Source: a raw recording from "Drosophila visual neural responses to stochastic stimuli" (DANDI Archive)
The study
The authors altered ion channel expression in single cell types of the fly motion-detection circuit to ask how input timing sets speed tuning. T4 (light edges) and T5 (dark edges) are direction-selective; T4 is excited by Mi1 and Tm3 and inhibited by Mi4 and CT1.

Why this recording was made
It is one of many across manipulated and control genotypes, not chosen for what it shows, and may be uneventful. Two-photon imaging (930 nm) of the optic lobe of a living female fly with RNAi against the potassium channel slowpoke in Tm3, upstream of the imaged cells. T4 and T5 express GCaMP6f, brighter when calcium rises. Left: fluorescence, fixed contrast. Right: dF/F against each pixel's 25th percentile in the clip, -28.5% (black) to +307.2% (white), dim pixels damped. The clip covers 0 to 59.69 s: raw frames 1-780 of 12762, four averaged per frame (about 0.31 s), assuming 13 Hz; the series header says 3 Hz, taken as an error. 1 px smoothing, 2x enlargement. Stored frames appear already motion-corrected, so black margins or jumps may occur; bleaching is uncorrected. Stripes or uniform flicker are probably stray stimulus light. Visual stimuli were used, but which and when is not stored. Scale and orientation unknown.

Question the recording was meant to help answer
How do T4 and T5 respond to visual stimuli when slowpoke is targeted in Tm3?

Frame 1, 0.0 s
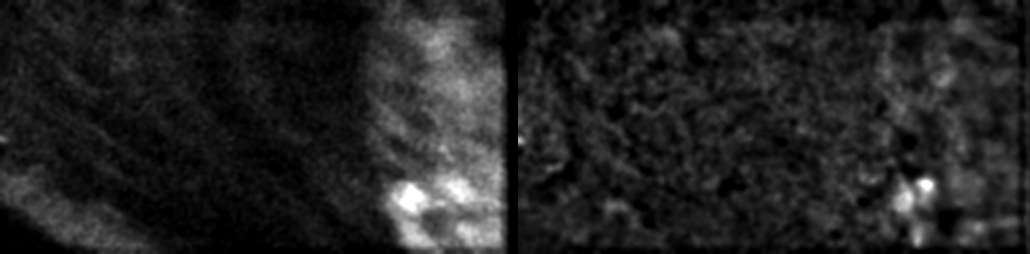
The T4 and T5 neurons here carry motion signals into the fly's brain, and none is convincingly active yet. T4 dendrites sample the innermost medulla layer and T5 dendrites the first lobula layer; both send axons to the lobula plate, where four layers each represent one direction of motion. The bright, patchy neuropil is probably lobula plate, and the dim band on the far side, with faint oblique fibres between, could be the T4 dendrite layer with axons leaving it, though orientation is unknown.

T4 becomes direction selective by combining excitation and inhibition that arrive with different delays from neighbouring points in space. Slowpoke is a calcium-activated potassium channel that helps repolarize cells, so its knockdown in Tm3 may change the timing or size of this excitatory input. Tm3 is not among the main T5 inputs, which are Tm1, Tm2, Tm4, Tm9 and CT1 [PMC6338461], so T5 may serve as a partial comparison.

In the dF/F view, two or three adjacent spots at one end of the neuropil stand far above baseline. They lie along the edges of the brightest terminal clusters, and the whole neuropil is offset here from its usual position, so most of this signal probably comes from displaced bright tissue and not from calcium.

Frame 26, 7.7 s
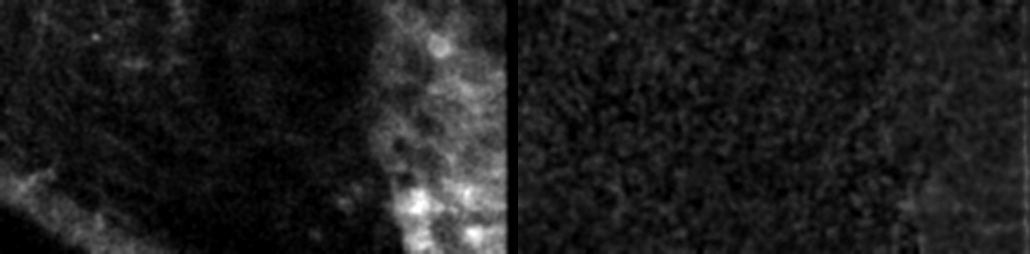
The T4 and T5 neurons settle to a quiet baseline as the tissue settles into position. The neuropil starts well out of place, jumps most of the way back within 0.3 s and reaches its resting position after about 4 to 5 s. The active-looking spots follow that course, losing more than half of their peak dF/F in the first 0.3 s and most of the rest as the offset disappears. They lay along the edge of a terminal cluster that still fluoresces strongly at 7.7 s, so displacement explains them better than a calcium transient.

One oblique fibre between the neuropil and the far band brightens at 0.3 s and fades by the next frame. A brief calcium rise in one axon is possible, but the tissue is still moving then and a fibre crossing the plane would look similar.

The ring-shaped profile in the neuropil and a fine process on the far band become clearer, and the brightest terminals lose about a tenth of their fluorescence, through settling, bleaching or a small fall in resting calcium. With no sustained response, this stretch says little about the Tm3 knockdown.

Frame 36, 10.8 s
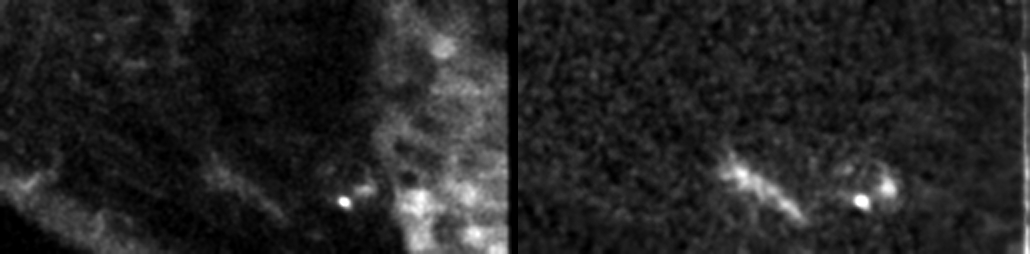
A set of T4 or T5 processes begins to fire in sequence, probably T4 cells meeting a light edge that has started to cross the fly's view. The faint haze over the whole field has risen since about 8 s, as stray light from a brightening display would. The far band gains about a fifth near 9.5 s, then small spots beside the neuropil flicker up. At 10.5 s two of these spots become bright while a patch further into the fibre zone is only starting; by 10.8 s a slender oblique process beyond them is bright as well.

This order suggests neighbouring axons recruited one after another and not a single neuron lighting everywhere at once. The neuropil and the far band keep their places, and its dark gaps are unchanged, so real activity is much more likely than movement.

The haze is only an indirect sign of the stimulus, but other flies of this dataset, controls included, show the same haze and responses starting within a few seconds of this time. The large neuropil does not respond yet. Because a control responds too, the event cannot be assigned to the Tm3 knockdown.

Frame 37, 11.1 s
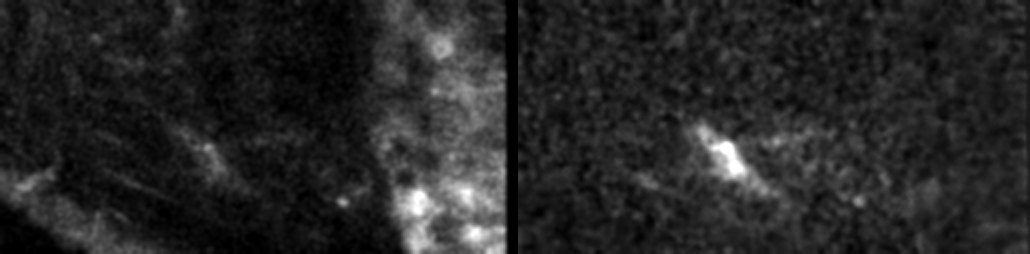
The wave of calcium moves on to the next T4 or T5 neurites, which is what a moving edge crossing one receptive field after another would produce. Over about 0.3 s the centre of activity moves about a tenth of the field's width, away from the neuropil. Each part of the fibre zone rises and falls where it lies: the near end of the oblique process loses two thirds of its signal, its middle doubles, and a stretch that was silent at 10.8 s comes up strongly.

The compact spot falls to under a third of its rise but stays in view at the same place. That is a decay of about 4 per second, within the 1 to 5 per second reported for GCaMP6 indicators at 20 °C [PMC5138832]. The terminal clusters hold still, so a sliding tissue plane is now the weaker explanation.

One signal travelling along a single axon is a poor fit, since electrical conduction should cover such a distance in milliseconds. Several axons firing in turn fits better. The neuropil still shows little response, so nothing here can be assigned to the Tm3 knockdown.

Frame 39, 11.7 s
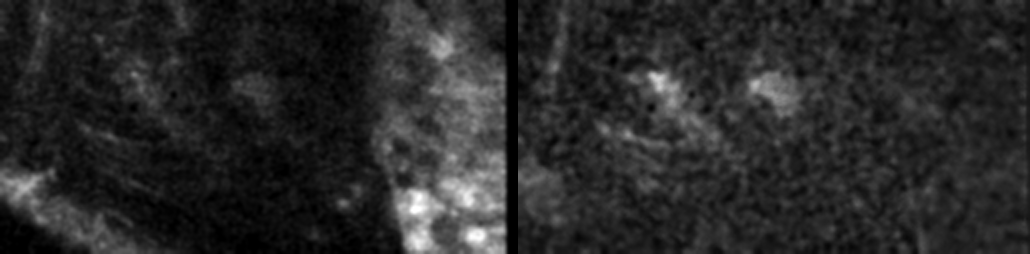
The calcium wave keeps passing from one group of T4 and T5 neurites to the next, moving further from the neuropil. Over 0.6 s the oblique process breaks into beads and dims as its far end lights, a thin fibre nearer the far band comes up briefly, and another process appears beyond it. Every point is bright for only one or two frames.

A rounded, evenly lit patch also emerges between the oblique process and the neuropil, out of a faint streak, and advances alongside it. Two separate files of neurites moving together in this way would be expected if both belong to the same strip of the fly's visual map and a single edge is crossing it. The patch could be a bundle of axons cut obliquely or, less likely, a cell body.

The far band starts to brighten at its outer end. If it is the T4 dendrite layer, T4 cells are now being excited there too. The neuropil and band hold their positions, so tilted fibres sliding through the plane would need movement confined to the fibre zone. A normal control also responds at this time, so nothing here bears on the Tm3 knockdown.

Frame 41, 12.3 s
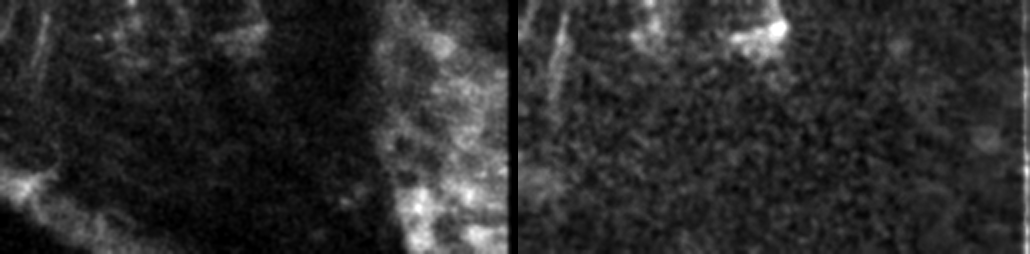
T4 neurons now respond in their probable dendrites and their terminals as well as in the fibre zone. The outer end of the far band roughly doubles its fluorescence by 12.0 s, a strong rise for what may be the T4 dendrite layer, and one round terminal cluster in the neuropil brightens by 12.3 s, lifting its surroundings by about 30%. Both stay in place, so calcium explains them better than movement.

In the fibre zone the wave reaches the edge of the field. The beaded process and the rounded patch have gone dark where they were, and the next neurites along the same two paths are lit instead. The patch is succeeded by an angular bar whose bright corner meets a thin process, more like a bundle or branching neurite than a soma. The long, straight fibres beyond them sharpen at the same time, nearest the bright end of the band.

The haze has climbed steeply with the wave, as it would while a light edge fills a display, and T4 is the type that answers moving brightness increments [PMC5582866]. No stimulus record confirms this, and the Tm3 knockdown cannot be judged from one fly.

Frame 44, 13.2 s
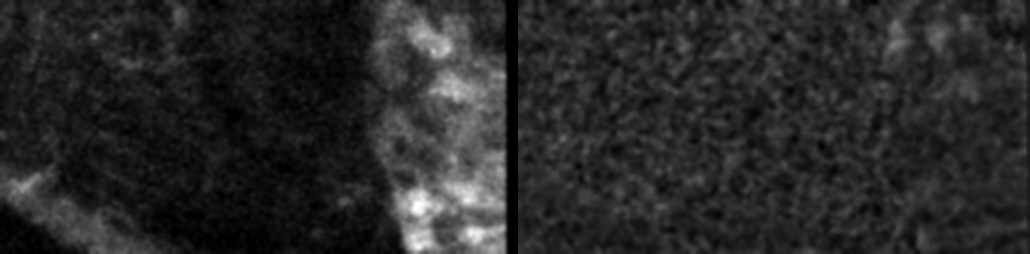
The calcium wave leaves the fibre zone and T4 terminals at the far end of the neuropil take it up. The angular bar dims within about 0.3 s while the outermost straight process brightens briefly, and by 12.9 s the wave has run off the edge of the field. Just before that, one thin process runs almost to the far band, as a T4 axon leaving its dendrite layer would, though orientation remains unknown.

The terminal clusters at that end of the neuropil rise by about 20 to 40% at 12.9 s, in two broad patches, while the dark gaps beside them keep their shape. This is a clear response, and it comes after the mid-neuropil cluster at 12.3 s, so the terminals follow the same order as the fibres. The lobula plate is retinotopic, so an edge should reach them in sequence.

The neurites do not light again in reverse order as the wave ends. Tissue returning to an earlier plane would carry the same fibres back through it, so an excursion in depth is unlikely. The Tm3 knockdown still cannot be judged.

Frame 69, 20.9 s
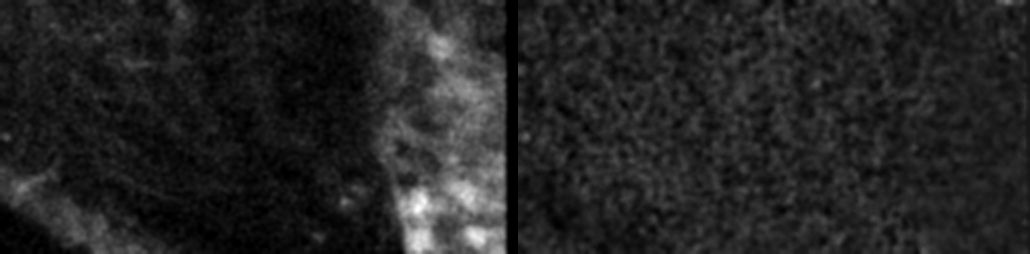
The T4 and T5 neurons return to an even baseline and stay there, with no new response in the neuropil, the fibre zone or the far band. The terminals that rose at 12.9 s decay in place over about two to three seconds and are close to baseline by about 16 s. Their lobed outline softens as they dim, which calcium leaving some arbors of a cluster would explain. This is slower than the decay of single spots in the fibre zone, perhaps because many cells with staggered timing end in each cluster.

The haze meanwhile stays high and steady for most of the interval. If it is stray light, the display is probably bright and unchanging, and silence is then expected, because T4 and T5 answer moving edges and give little to a constant scene.

The terminals at the other end remain the brightest but show almost no dF/F, so their brightness probably reflects dense GCaMP6f-filled processes or steady resting calcium. Because dF/F is measured within this clip, it would hide a constant rise caused by the Tm3 knockdown.

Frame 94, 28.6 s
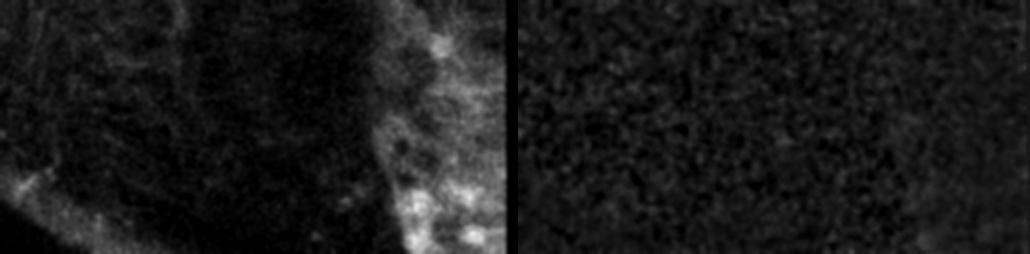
A second wave of calcium passes through the neurites of the fibre zone, and this time T5 cells are the better candidates. The haze falls from about 21 to 26 s, as it would if a dark edge crossed a bright display, and T5 answers moving brightness decrements [PMC5582866]. The outer end of the far band, which doubled at 12.0 s, barely changes now, as expected if it is T4 dendrites.

One thin oblique process nearest the far band lights first, faintly by 22.2 s. A compact spot follows at 23.1 s, a longer oblique process with a spot and a pair of patches at 23.4 s, and further patches toward the edge of the field by 24.0 s. The order is again away from the neuropil's bright end, as in the first wave, but with different fibres prominent. The long process and patches then dim in place and reach baseline by about 26 s.

Terminals respond weakly: those at the neuropil's bright end gain about 12 to 14% near 23 s, others about 10% near 25 s.

Tm3 is not a main T5 input, so this wave could serve as an internal comparison, but T4 and T5 fibres cannot be separated here and the Tm3 knockdown remains untested.

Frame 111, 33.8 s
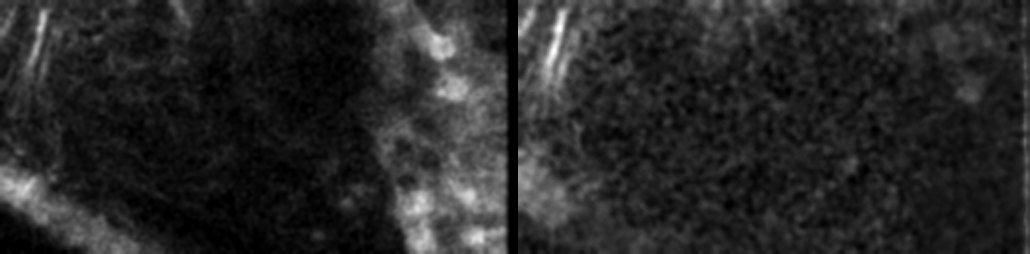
T4 neurons respond strongly in probable dendrites, axons and terminals together, as the haze begins to rise again. From about 32.5 s the far band brightens along most of its length, by 50 to 75% in its middle and inner parts near 33 s, and its outer end more than doubles by 33.8 s. A fibre at the outermost margin lights by 32.9 s and a bundle of parallel fibres nearer the neuropil by 33.8 s, when two terminal clusters have also risen by roughly 20 to 30%.

A light edge crossing the display again would excite T4 columns in turn like this. The band and fibres progress in opposite directions, which crossing axons cannot explain, since T4 axons keep their order between medulla and lobula plate [PMC6797552]. The angle of the section or the layout of different T4 subtypes may be responsible.

Before this, around 30.5 s, the whole tissue shifts sideways for about a second, more than at any time since the start. No wave of fibres and almost no terminal signal accompanies it, so displacement of this kind does not produce the responses seen here.

Without a matched control, the effect of Tm3 knockdown cannot be judged.

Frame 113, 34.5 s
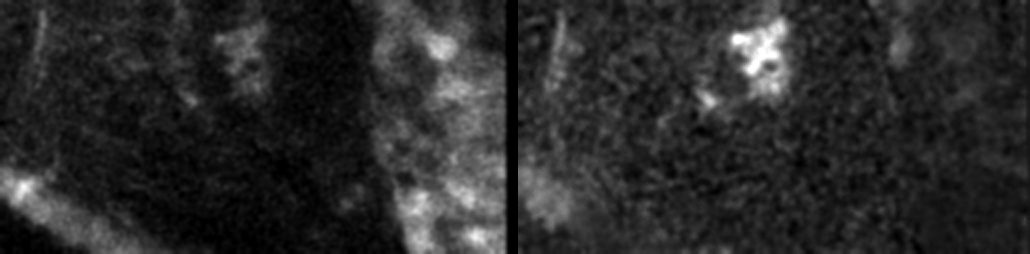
The T4 wave enters the fibre zone from the edge of the field, so it now travels the opposite way to the wave at 10.5 to 12.6 s. At 34.2 s a ragged patch lights at that edge, and by 34.5 s a compact, lobed group further in is bright, with a dark hole and a small separate spot beside it. It is probably a tangle or bundle of neurites, or GCaMP6f-filled cytoplasm around cell bodies, whose nuclei usually look dark. It lies where the rounded patch ended the first wave, so the same neurites were last then and are among the first now.

The change of form within 0.3 s fits neighbours being recruited one after another, because the points near the edge are already fading as those further in reach their peak. An edge moving in the opposite direction across the fly's view would reverse the order in just this way.

The parallel fibres dim, the far band stays strongly raised at its outer end, and the terminals at the near end of the neuropil remain up. Slight tissue movement accompanies this, but a control fly also responds at this time. The Tm3 knockdown still cannot be judged.

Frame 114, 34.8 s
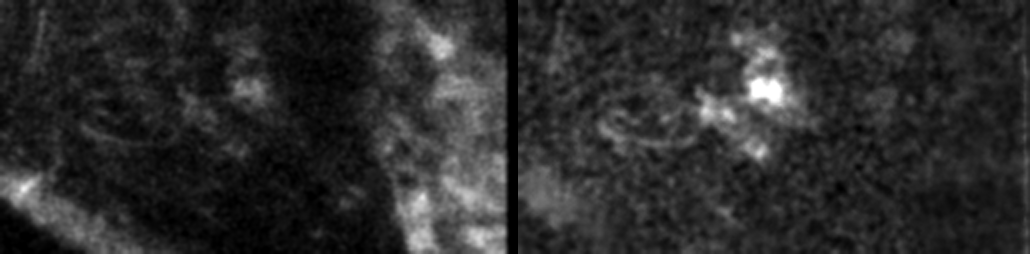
The T4 neurites of the fibre zone keep lighting and fading in turn, now further toward the neuropil's bright end. Within 0.3 s the upper lobes of the tangle lose more than half their signal, while the part just below its dark hole becomes the brightest point. The hole and a spot at the tangle's upper edge stay almost in place, so sideways sliding explains this poorly.

A second spot joins the small separate one, another rises below them, and a thin curved process appears toward the outer side of the field. A moving edge would excite neighbouring columns and their axon bundles in such an order. The dimming is steep but no faster than the decay of single spots in the first wave, which also faded in place.

The far band's dF/F weakens as the wave moves on. The terminals do respond: those at the end nearest the wave's start are still raised, and the middle of the neuropil gains about 12%, later than the first clusters, as a retinotopic sweep would predict. The Tm3 knockdown cannot be judged from this one fly.

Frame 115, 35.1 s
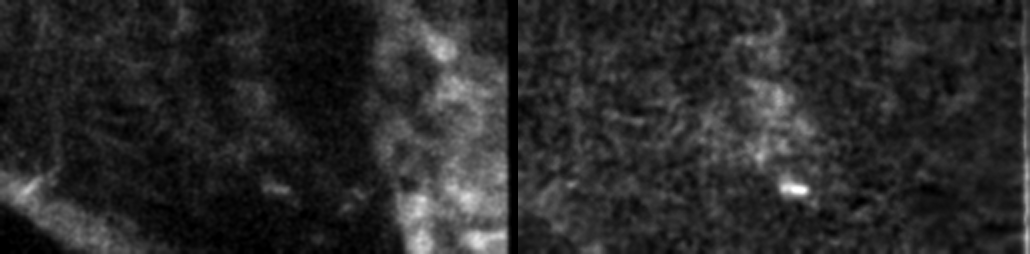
The T4 wave moves past the tangle to the next neurites along the fibre zone. Within 0.3 s the tangle's brightest core falls by about 70%, leaving a diffuse glow at the same place, and the dark hole, the paired spots and the thin curved process fade with it. The glow is what slower calcium decay in many overlapping neurites would leave, whereas processes that had left the plane would leave little.

A compact, short bar lights beyond the tangle, where nothing stood out before, in the same direction the wave has been taking. It is probably a bundle or single axon whose cells see the next strip of the visual field.

The far band's dF/F has largely faded, in step with the wave leaving the part of the map it represents. The terminal clusters hold their places, with those at the wave's starting end still somewhat raised. A slight tissue shift accompanies this but cannot produce an ordered march of separate sites. The Tm3 knockdown cannot be judged.

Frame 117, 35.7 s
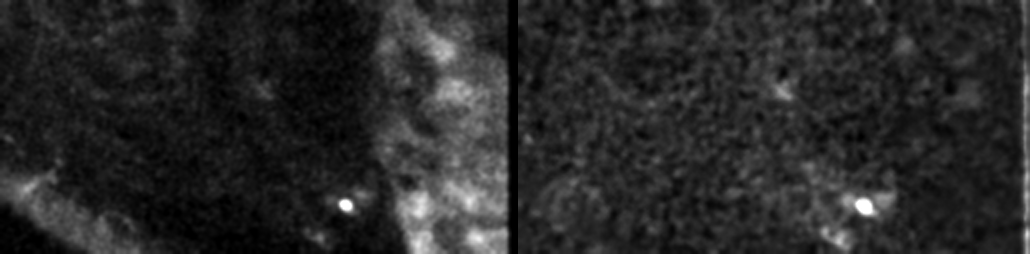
The wave reaches the neurites beside the neuropil edge, and one T4 or T5 process there becomes very bright, most likely through calcium. Its faint spot is already present at 35.1 s, begins to rise at 35.4 s, and by 35.7 s reaches more than three times its resting level, outshining every terminal cluster. It does not move, which fits calcium entering an axon cut across by the plane.

This spot is the same one that lit up at 10.8 s. It was among the first sites then and is among the last now, so the whole chain of neurites has been recruited in reverse order. Neighbouring axons whose cells view adjacent points in space would do this if an edge swept first one way and then the other.

The short bar fades over the same 0.6 s, and small spots appear between it and the neuropil edge. A small ring on the far band and a slight change in cluster outline show that minor focal change may contribute. Two terminal clusters still show weak dF/F. This event alone cannot show what Tm3 knockdown does.

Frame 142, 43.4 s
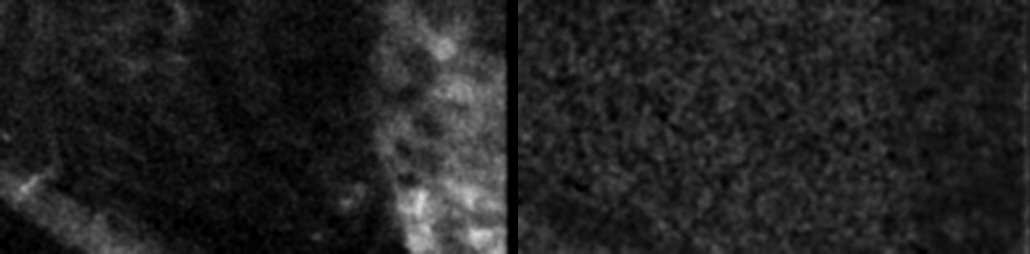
The T4 and T5 neurons return to an even baseline, and the process that flashed beside the neuropil edge decays where it lies. It is still bright at 36.0 s, loses more than half of its rise by 36.3 s and is nearly quiet by 36.9 s, while a faint spot remains at the same place for the rest of the interval. This brief tail in a fixed process is good evidence that the flash was calcium. A faint patch in the fibre zone near 39.1 to 39.4 s is too weak to call a response.

The haze stays high and steady from about 36 s onward, so the display is probably bright and unchanging, and motion detectors have little to report.

Bouts of activity began near 10, 22 and 33 s, each followed by quiet. The first and third came as the haze rose and the second as it fell, so a display stepping between dark and bright through moving edges is the likely drive. Other flies, including a control, respond at nearly the same times, which makes this fly's own movement a poor explanation. The Tm3 knockdown still cannot be judged.

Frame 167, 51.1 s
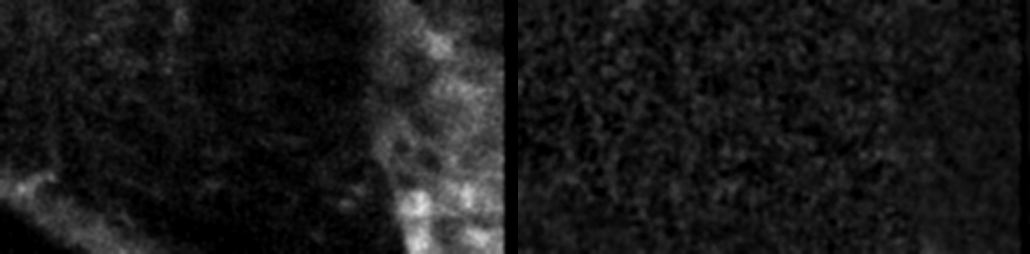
A wave of calcium passes through the fibre zone once more as the haze falls, probably T5 neurites answering a dark edge. Faint patches light near the edge of the field from about 46.2 s and move inward by 46.8 s. By 47.4 s a long oblique process with a fainter parallel neighbour and a pair of elongated patches are bright, and at 47.7 s a compact spot near the neuropil peaks. Nearly all the dF/F is gone by 48.6 s, yet a thin, dim fibre still runs along the oblique process's line, so it dims without leaving the plane.

The set closely resembles the one at 23.4 s, when the haze also fell, but the order is reversed: edge of the field first, neuropil side last. The same neurites recruited in opposite orders point to a dark edge moving the other way.

The terminals rise by only about 10%, first at the end nearest the wave's start and later toward the other. The outer end of the far band again changes little, while its inner part gains about a quarter to a half, some of it perhaps from fibres running beside it. The Tm3 knockdown cannot be judged.

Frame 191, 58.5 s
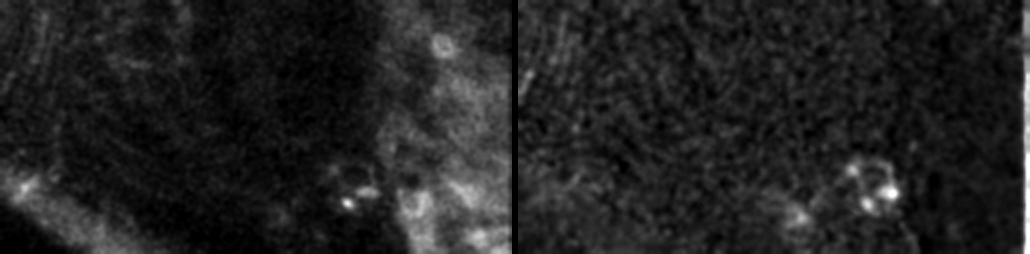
T4 neurons start to respond again after a quiet stretch, first in the far band and then in neurites beside the neuropil. The haze is low until about 56 s and then climbs, as in the earlier light-edge bouts. The middle and inner parts of the band gain about 40 to 50% by 57.8 s and its outer end about 40% by 58.2 s, so dendrites probably lead.

Faint spots lie beside the neuropil edge throughout the quiet. By 57.2 s they carry a weak dF/F rise, and by 58.5 s they form a broken ring around a dark centre, with a diffuse patch further into the fibre zone. The ring could be axons in a bundle or cytoplasm around a nucleus. It includes the spot that flashed at 10.8 and 35.7 s.

One terminal cluster becomes ring-shaped, parallel fibres sharpen and the tissue shifts slightly, so some refocusing is present. It does not explain spots that brighten at sites already lit in earlier waves, at the phase of the haze when they are expected to light.

This bout begins about 47 to 48 s after the first. The Tm3 knockdown still cannot be judged.

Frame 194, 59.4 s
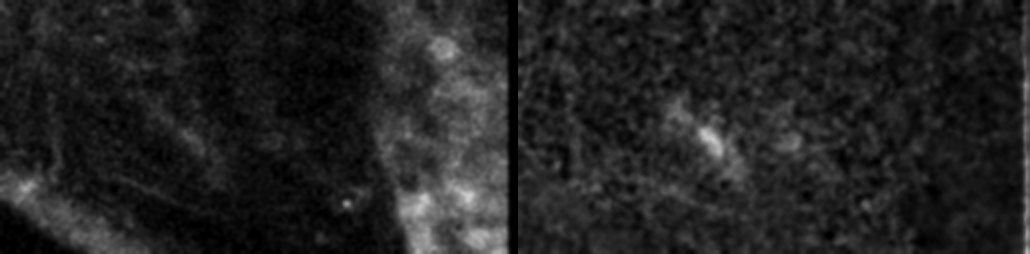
The T4 wave travels out through the fibre zone again, repeating the first one almost step for step. By 58.8 s the ring brightens in place, strongest at one spot, and the diffuse patch has become an oblique process. A thin curved process seems to join the two, so they may belong to one bundle or arbor.

By 59.1 s the ring has mostly gone and the oblique process is brightest in its middle; by 59.4 s activity lies further from the neuropil and a thin fibre appears near the far band. Each site rises and falls in its own place. The brightest spot loses about 80% of its rise in 0.3 s but stays faintly visible.

These three patterns match those at 10.8, 11.1 and 11.4 s, exactly 48.0 s earlier. A timed stimulus would replay so precisely, with a light edge moving in its original direction, whereas spontaneous firing or movement would be unlikely to. A small tissue shift is present but the terminal clusters barely move, and they do not respond clearly yet. The repeat gives no measure of the Tm3 knockdown by itself.

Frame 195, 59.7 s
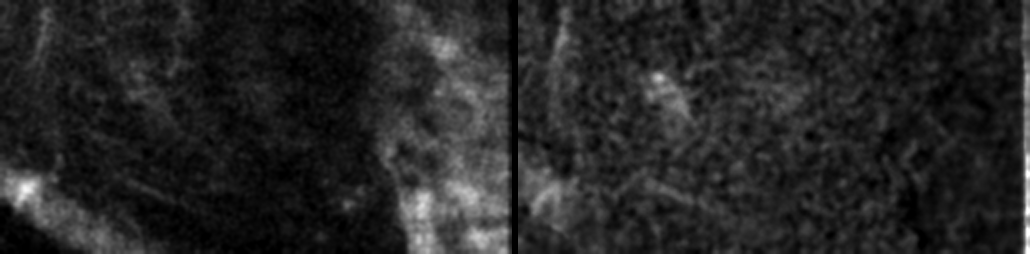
The T4 wave moves on along the fibre zone, and the outer end of the far band, probably T4 dendrites, responds strongly. Within 0.3 s that part of the band more than doubles its resting fluorescence, as it did near 12.0 s and 33.8 s, and much less in either bout when the haze fell. A signal confined to light-edge bouts is what T4 dendrites should give.

In the fibre zone the core of the oblique process has faded, and the signal now lies further from the neuropil as a spot with a diffuse tail, while a long, straight process sharpens near the outer margin. This is the same stage the first wave reached at 11.7 s, again 48 s earlier.

The terminal clusters have no clear response yet. In the first wave they rose about 0.6 to 1.2 s after this stage, so their silence here is not evidence of a weak response. Slight tissue movement accompanies the change. The clip ends mid-wave, leaving the effect of Tm3 knockdown unresolved.

